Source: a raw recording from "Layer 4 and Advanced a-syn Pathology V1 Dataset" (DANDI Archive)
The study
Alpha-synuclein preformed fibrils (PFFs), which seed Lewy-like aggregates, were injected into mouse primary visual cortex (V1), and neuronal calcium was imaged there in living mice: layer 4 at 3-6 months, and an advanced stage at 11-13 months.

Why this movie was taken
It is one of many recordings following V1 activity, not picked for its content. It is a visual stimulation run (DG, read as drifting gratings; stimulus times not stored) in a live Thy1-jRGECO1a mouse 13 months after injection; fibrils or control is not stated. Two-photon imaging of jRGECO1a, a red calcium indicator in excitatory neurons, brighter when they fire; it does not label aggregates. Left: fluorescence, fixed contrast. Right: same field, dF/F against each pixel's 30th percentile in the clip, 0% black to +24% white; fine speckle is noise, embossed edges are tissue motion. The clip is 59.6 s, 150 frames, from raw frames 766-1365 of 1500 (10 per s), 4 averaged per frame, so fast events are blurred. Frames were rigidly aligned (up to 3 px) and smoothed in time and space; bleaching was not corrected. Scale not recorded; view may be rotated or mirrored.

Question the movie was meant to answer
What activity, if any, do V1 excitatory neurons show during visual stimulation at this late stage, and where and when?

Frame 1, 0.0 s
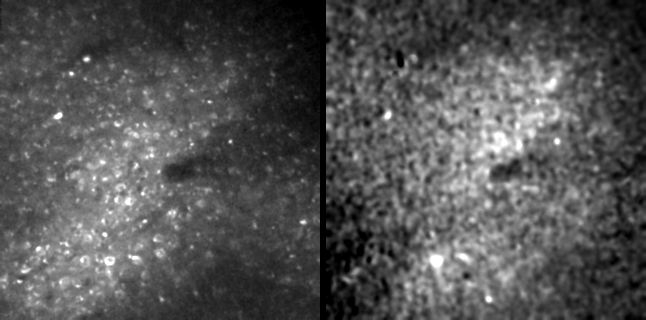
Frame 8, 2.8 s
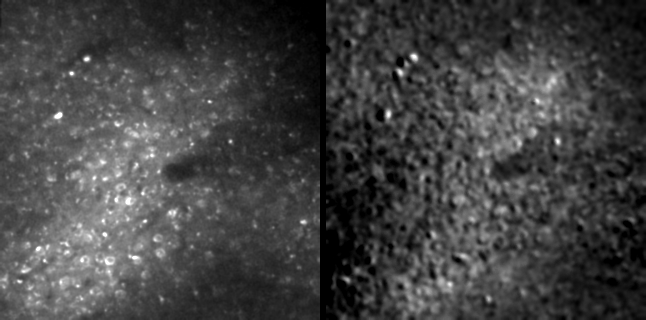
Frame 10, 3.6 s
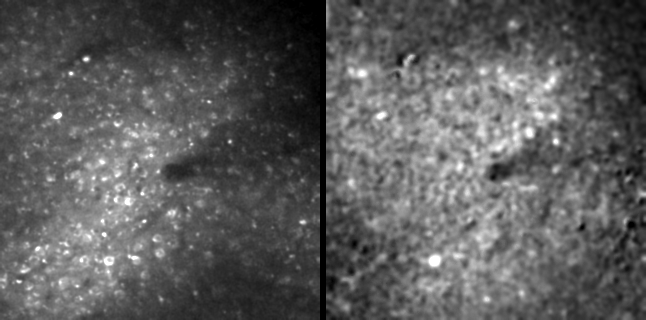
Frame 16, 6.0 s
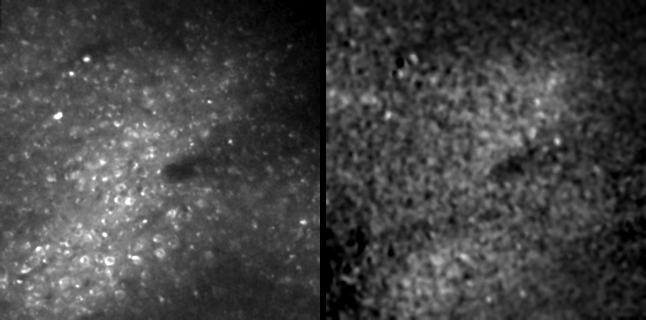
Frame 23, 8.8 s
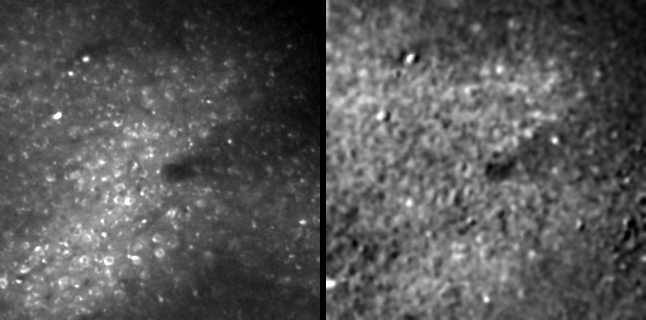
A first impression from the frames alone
Shared neuropil calcium recurs about every four seconds and rides through a large slow dimming. In the frames, deep troughs fall near 10.8, 14.8, 18.4, 22.0, 30.8 and 34.8 s, and late crests and troughs (53.2-58.8 s) keep a similar spacing. The rhythm is hard to see at about 38-41 s. In healthy V1, neuropil can follow repeated gratings, so a fixed stimulus cycle is a likely inference. A slow internal rhythm, or movement and focus change tied to behaviour, could also produce it. If visual, it would show that population drive survives 13 months after injection even though single-cell firing looks sparse.

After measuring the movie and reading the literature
Visual cortex brightens on a four-second cycle
In a mouse from a study of Parkinson-type protein clumps, the diffuse glow in visual cortex rises and falls about every 4.0 seconds, as it did in the same patch two months earlier; a repeating visual stimulus is the likeliest cause, but stimulus times were not stored, so this is untested.

First, what is missing: alignment to stimulus times, a grey-screen control and a calcium-insensitive channel, the tests that would settle the cause, cannot be run on these files. One prediction came out against the simple visual account: 2 of 5 other grating runs show no clear four-second rhythm.

What is seen is a slow pulse of the diffuse glow. The troughs fall where the first reader put them, and autocorrelation peaks at every multiple of 4 s up to 28 s. The period is 3.99 s (SE 0.036), shared by all quadrants. It is small, 1.64% of fluorescence, weakens through the clip and nearly vanishes at 36-40 s. Against red noise the clip alone is modest (p 0.034 at any frequency; 0.048 with a stricter model). With 4 s fixed, the other five movies support it jointly (p 7e-5 or smaller).

Counting the main clip, it is present in 4 of 6 movies and 3 of 4 mice, one of them (rec_16238676) on mixed tests. The 11-month recording of this mouse shows the very same field (image correlation 0.99). Two months apart the crests lie at 1.45 and 1.38 s of a 4 s cycle counted from recording start; chance of so close a match is 3.5%, from a single pair. A programmed grating-plus-grey cycle explains a fixed period and repeatable start; an internal rhythm does so poorly. This is inference, about 80%.

Other mice crest at 0.31 and 0.01 s, so a common trigger and response is not shown. Removing sharpness and motion takes over half the amplitude in the 11-month clip and most in mouse 1232, against 1.64 to 1.32% here. Brighter neuropil would itself lower sharpness, so this is ambiguous, and axial movement remains open. Compact structures partly follow the field (slope 0.71), so 'neuropil only' is not shown and a multiplicative part is possible. Screen light is excluded by vessel shadows. Detrending and frame averaging do not create the peak, and the near-uniform phase map argues against a scanned heartbeat alias.

The slow 14.5% dimming is shared by compact structures with little sharpness change, so bleaching is likeliest.

Survival of population drive through 13 months of pathology is untested: injection is not stated. Nearest known work, PMC5519560, already describes coherent, reliable neuropil responses to gratings in healthy V1. What remains is a modest new case with another indicator at a late age, and a probable 4 s stimulus period missing from the metadata.

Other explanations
1. Internal slow rhythm (vasomotion, breathing, sedation-like up-states): about 7%. For: field-wide, variable amplitude, missing in 2 of 6 movies. Against: same period in different mice, no phase wander, the one phase match two months apart.
2. Axial tissue movement or focus change, possibly itself time-locked to stimuli: about 6% as main cause. For: sharpness tracks brightness (-0.38 main, -0.80 rec_16238431, -0.76 rec_16238676) and regressors cut amplitude strongly in the latter two. Against: brighter neuropil itself lowers normalised sharpness; lateral shift explains 2% in main. Axial position is not measurable here.
3. Laser-power ripple or blood absorption (multiplicative): about 6%. For: compact structure moves with the field in main (slope 0.71). Against: slope 0.33 in the same field at 11 months, 0.09 in rec_16238676.
4. Screen light or additive signal: about 1%. Amplitude grows with fluorescence in main; dark vessel 0.12 against tissue 0.81 in rec_16238459.
5. Sampling and excerpting: below 1%. Detrending by line, cubic or two Gaussian widths leaves peak and crest unchanged. Four-frame averaging passes only about 0.1 of breathing-range aliases (2.25-2.75 Hz), but 0.89 of a 9.75 Hz one. A heartbeat or mains alias would shift phase from top to bottom of a scanned frame, whereas the phase map is nearly uniform (inference).
Slow dimming: bleaching favoured (about 70%, inference) over defocus or falling activity.

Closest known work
Nearest: PMC5519560 (opened, passages read). Healthy mouse V1: neuropil patches respond to drifting gratings more reliably than somata and are highly correlated across at least 200 um (OGB, GCaMP6s). Same: coherent neuropil signal with repeated gratings. Differs: 4-8 week mice, known stimulus times, roughly 2 s cycle, other indicators. Left as new: only that a similar field-wide 4 s signal is present in jRGECO1a mice of this late fibril study, and in one field at both 11 and 13 months.
PMC6971207 (opened, passages): layer 4 neuropil calcium under phase-reversing gratings, with plasticity opposite to somata; endoscope, GCaMP.
PMC6181368 (opened, passages): Thy1-jRGECO1a V1 cells respond to drifting gratings; neuropil subtracted; no fibrils or ageing.
PMC8643497 (opened, passages): cortical calcium imaging 9 months after striatal fibrils; neuropil subtracted, no grating response in the passages found.

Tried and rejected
Light leak: rejected. Lateral motion as main cause: rejected in main. Detrending, smoothing or averaging as the origin: rejected, with the p values at any frequency only 0.034 for main, 0.009 for rec_16238431, 0.037 for rec_16238459, 0.092 for rec_16238676. One stimulus clock and response shared by all movies: not supported; zero-lag correlations on raw time are -0.22 to 0.17. Pure neuropil signal: not shown in main. Split-half amplitude maps repeat moderately (0.60 main, 0.63 rec_16238431) and poorly elsewhere (0.09-0.20). My first statement that 4 of 5 other movies repeat it is narrowed to 3 of 5, and the animal-specific reading of the waveform to one field. Could not be run: stimulus alignment, grey-screen control, all 1500 raw frames, running and pupil regression, axial focus measurement.

